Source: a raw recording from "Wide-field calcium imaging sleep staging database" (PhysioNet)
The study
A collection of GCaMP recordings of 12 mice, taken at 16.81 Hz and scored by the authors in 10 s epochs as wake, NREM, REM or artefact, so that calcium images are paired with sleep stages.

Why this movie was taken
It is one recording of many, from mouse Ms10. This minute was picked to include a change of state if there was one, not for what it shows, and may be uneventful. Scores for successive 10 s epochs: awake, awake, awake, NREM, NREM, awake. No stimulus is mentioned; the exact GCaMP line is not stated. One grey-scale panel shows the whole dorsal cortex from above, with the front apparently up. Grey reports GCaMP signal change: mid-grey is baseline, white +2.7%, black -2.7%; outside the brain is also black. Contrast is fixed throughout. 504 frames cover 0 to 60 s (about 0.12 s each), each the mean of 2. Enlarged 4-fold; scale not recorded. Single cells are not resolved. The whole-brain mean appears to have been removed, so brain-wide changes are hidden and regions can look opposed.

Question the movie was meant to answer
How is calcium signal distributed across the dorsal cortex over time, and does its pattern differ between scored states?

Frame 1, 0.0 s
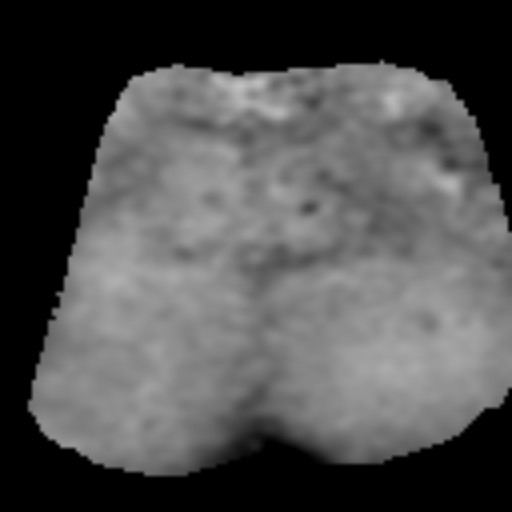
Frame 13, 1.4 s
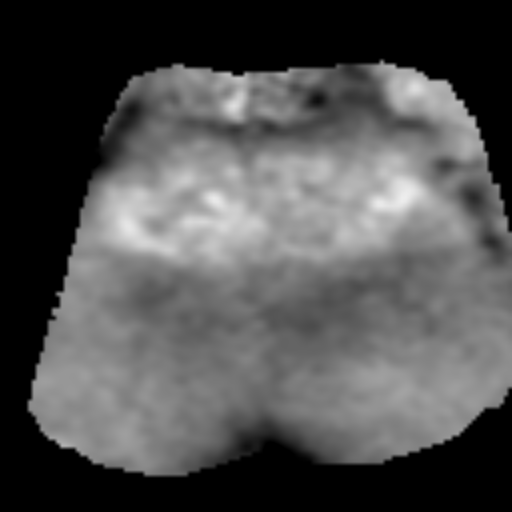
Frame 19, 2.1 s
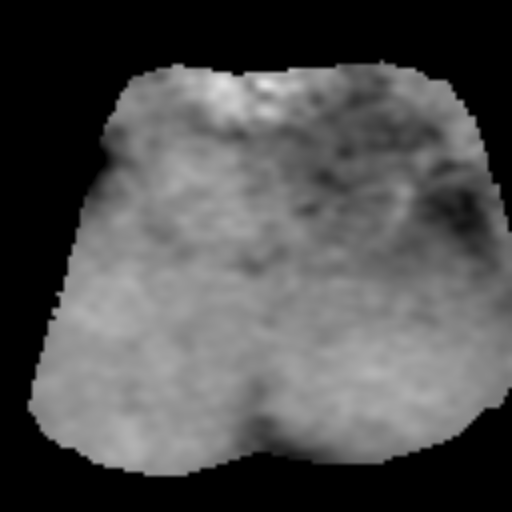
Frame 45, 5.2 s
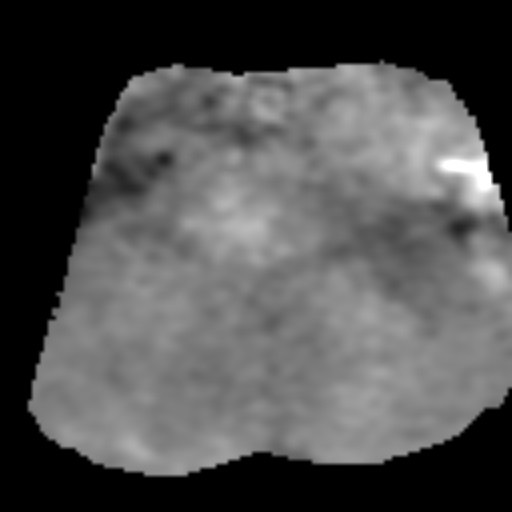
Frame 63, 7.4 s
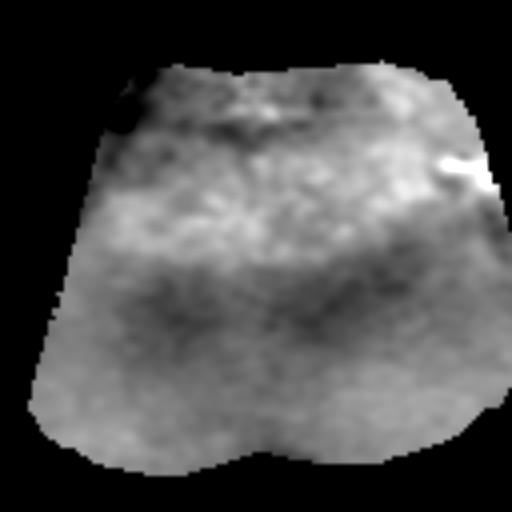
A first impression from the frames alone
Fixed spots in motor cortex reverse sign: dark in undershoots, bright in later co-active bands. Seen in frames: the same spots are dark at 0.0 (one spot), 8.5, 16.7, 17.1 and 37.5 s, and bright at 28.9, 54.6, 58.1, 58.7 and 59.9 s, overlapping closely in the close-ups. The notes treat the dark specks (vessels) and bright spots (firing or its glow) separately. Sharing the sign of the surrounding cortex suggests these sites amplify it, for example because baseline fluorescence over a vessel is low or haemoglobin correction is imperfect. A fixed gain cannot be the whole answer, because the spots are not bright in the bursts at 1.4 and 7.4 s. Inference: a slow change in vessel calibre or focus is added, so spot brightness may be a crude readout of vessel state. From other work, arterioles tend to dilate in NREM and constrict on waking, which would fit dark at 37.5 s and bright after 52 s, but 28.9 s was still scored awake.

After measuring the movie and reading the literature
Paired fixed specks share one flipping signal
Two tiny fixed specks, one on each side of the midline of one mouse's brain image, switch together between darker and brighter than their surroundings, probably because a fixed fine texture there exaggerates a signal shared by the front of the brain; what makes the texture is untested.

No raw fluorescence or reflectance was available, so the decisive test, whether a vessel or dim pixel lies under the specks, could not be run. What can be said is below.

The observation is real. Two specks sit at mirror positions beside the midline of motor cortex, and the dark and bright versions overlap to about one native pixel. The right speck swings from about -1.0 to +1.4% relative to its surround. One detail needs correcting: at 1.4 and 7.4 s they were already slightly brighter than their surround. They reverse together in 3 of 4 movies of this mouse, the left only just in one; they do not in the mostly-sleep movie, and no strongly linked mirror pair appears in single movies of two other mice. They are not alone: the main movie has 50 points meeting the same thresholds.

The reader proposed local amplification plus slow vascular change. Amplification has some support, with slopes of 1.35-2.0, but the nearby ring predicts held-out contrast poorly (R2 0.18), whereas the opposite speck predicts it well (0.73). The specks are peaks of a fixed pattern that recurs in two further movies (map r 0.75-0.79). Most of the front cortex rises and falls with them. The slow change also looks less separate than it first did: the long dark step in fc12 nearly disappears after regional signals are regressed out. This does not settle it, because 31-50% of the variance in those three movies remains, and it is still shared between sides (partial r 0.43-0.70).

The simplest reading is that a fixed optical texture over-weights a signal shared across frontal cortex. The signal may be calcium, uncorrected blood absorption or small focus changes; the last two look alike in my control. Sideways movement is unlikely: a simulated shift gives a dipole share of 0.99, the specks 0.07-0.23. Real neuronal hot spots remain possible, since a shared component exists above 2 Hz in two movies, in NREM as well as wake. Breathing or an aliased heartbeat could also produce it. Whole-brain mean removal may exaggerate the front-back opposition but cannot make specks.

Brightness as a gauge of vessel state in sleep is not supported. Wake, NREM and REM epoch means overlap across 24 epochs, although arterioles are reported to oscillate in NREM and dilate in REM. Too few epochs exist to exclude it.

Vessel artefacts and incomplete blood correction are well known. The dataset record is silent, and its parent papers were not found. The finding is best treated as a probable imaging artefact of one mouse's preparation, and a warning against reading such specks as neural hot spots.

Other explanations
1. Gain on the LOCAL ring only, about 5%. For: slopes 1.35-2.0, positive at zero lag in main. Against: held-out R2 0.18 in main and negative in the other three movies.
2. Real mirrored neuronal hot spots, about 15%. For: mirror symmetry, zero lag in main, and left-right r above 2 Hz of 0.48 in main and 0.27 in fc2 against a control 95th percentile of 0.10-0.12; seeding on the right speck finds the left at r 0.51. Against: that correlation is only 0.06-0.09 in fc11 and fc12, and the specks belong to a fixed texture with 50 reversing points. Dark excursions do not exclude it.
3. Vessel calibre as a sleep readout (first reader), about 5%. For: vessels can be slow and shared; an added slow change is not excluded. Against: pooled Ms10 epoch means overlap: wake -0.75 to 0.77% (14 epochs), NREM -0.51 to 0.29% (8), REM 0.22 and 0.30% (2). Contrast can fall 1.39% in 0.48 s, fast for dilation. Epochs are few and not independent.
4. Sideways image shift, about 2%. Against: a synthetic shifted spot has odd (dipole) share 0.99; the specks have 0.07-0.23. The control is one ideal round spot. The earlier gradient regression is a weak test, because a shift could itself make the main component.
5. Noise, display or other, about 8%. Against noise: same pixels in other movies.
Could processing make it? Whole-brain mean removal can create front-back opposition, including much of the posterior correlation, but not pixel-sized specks. Blood correction could. Two-frame averaging leaves 8.4 Hz sampling, so heartbeat can alias and breathing can enter above 2 Hz. One chosen minute per recording cannot show state dependence; contrast scaling differs per movie but was converted to percent.

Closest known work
Nearest: PMC5003860 (opened, passages read): wide-field GCaMP before blood correction shows strong vessel artefacts; correction depends on assumed pathlengths. Same: fixed vessel-like structure as an absorption error. Differs: passages read do not describe a mirrored pair reversing sign.
PMC12119086 (opened, passages): GFP signals vary with vessel cross-section and are heterogeneous over dorsal cortex. Same: possible mechanism. Differs: calcium-independent GFP, mainly two-photon.
PMC10592480 (opened, passages): vessel-like artefacts used to judge correction; correction inaccurate near a moving midline; breathing artefact at 1-4 Hz in reflectance, not fluorescence. Differs: jRGECO1a, thinned skull.
PMC7758068 (opened, passages) and PMC9941497 (opened, passages): arterioles oscillate in NREM, dilate in REM; the second also reports constriction on waking. Differs: diameter measured directly; our specks show no such order.
PMC13012183 (opened, passages): skull clearing; nothing matching found.
Left as new: only the particular mirrored pair in Ms10, with no demonstrated biology.

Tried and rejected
High-frequency noise as a proxy for a dim vessel pixel: 1.72x and 1.50x the median in main, but 1.17x and 1.08x in fc12 and about 1.2x near the specks in fc11; partly shared left-right, so not simple shot noise. No vessel shown.
A delayed negative blood response: troughs at 1.2-1.5 s in main, but the rhythm gives some troughs at negative lags too; undecided, not taken as blood.
In fc12 the 0.25-1 Hz seed map does not single out the left speck (r 0.25), and in fc11 neither band does.
The broadband control pairs in a check reach r 0.77 (main), 0.78 (fc12) and 0.67 (fc2), so the specks' 0.87, 0.86 and 0.68 exceed them only modestly, and the specks were picked for being conspicuous.
The claim that posterior cortex does not explain the fc12 step was withdrawn: slow correlation is -0.82.
The fc11 regression map is bright at the specks by construction and was not counted.

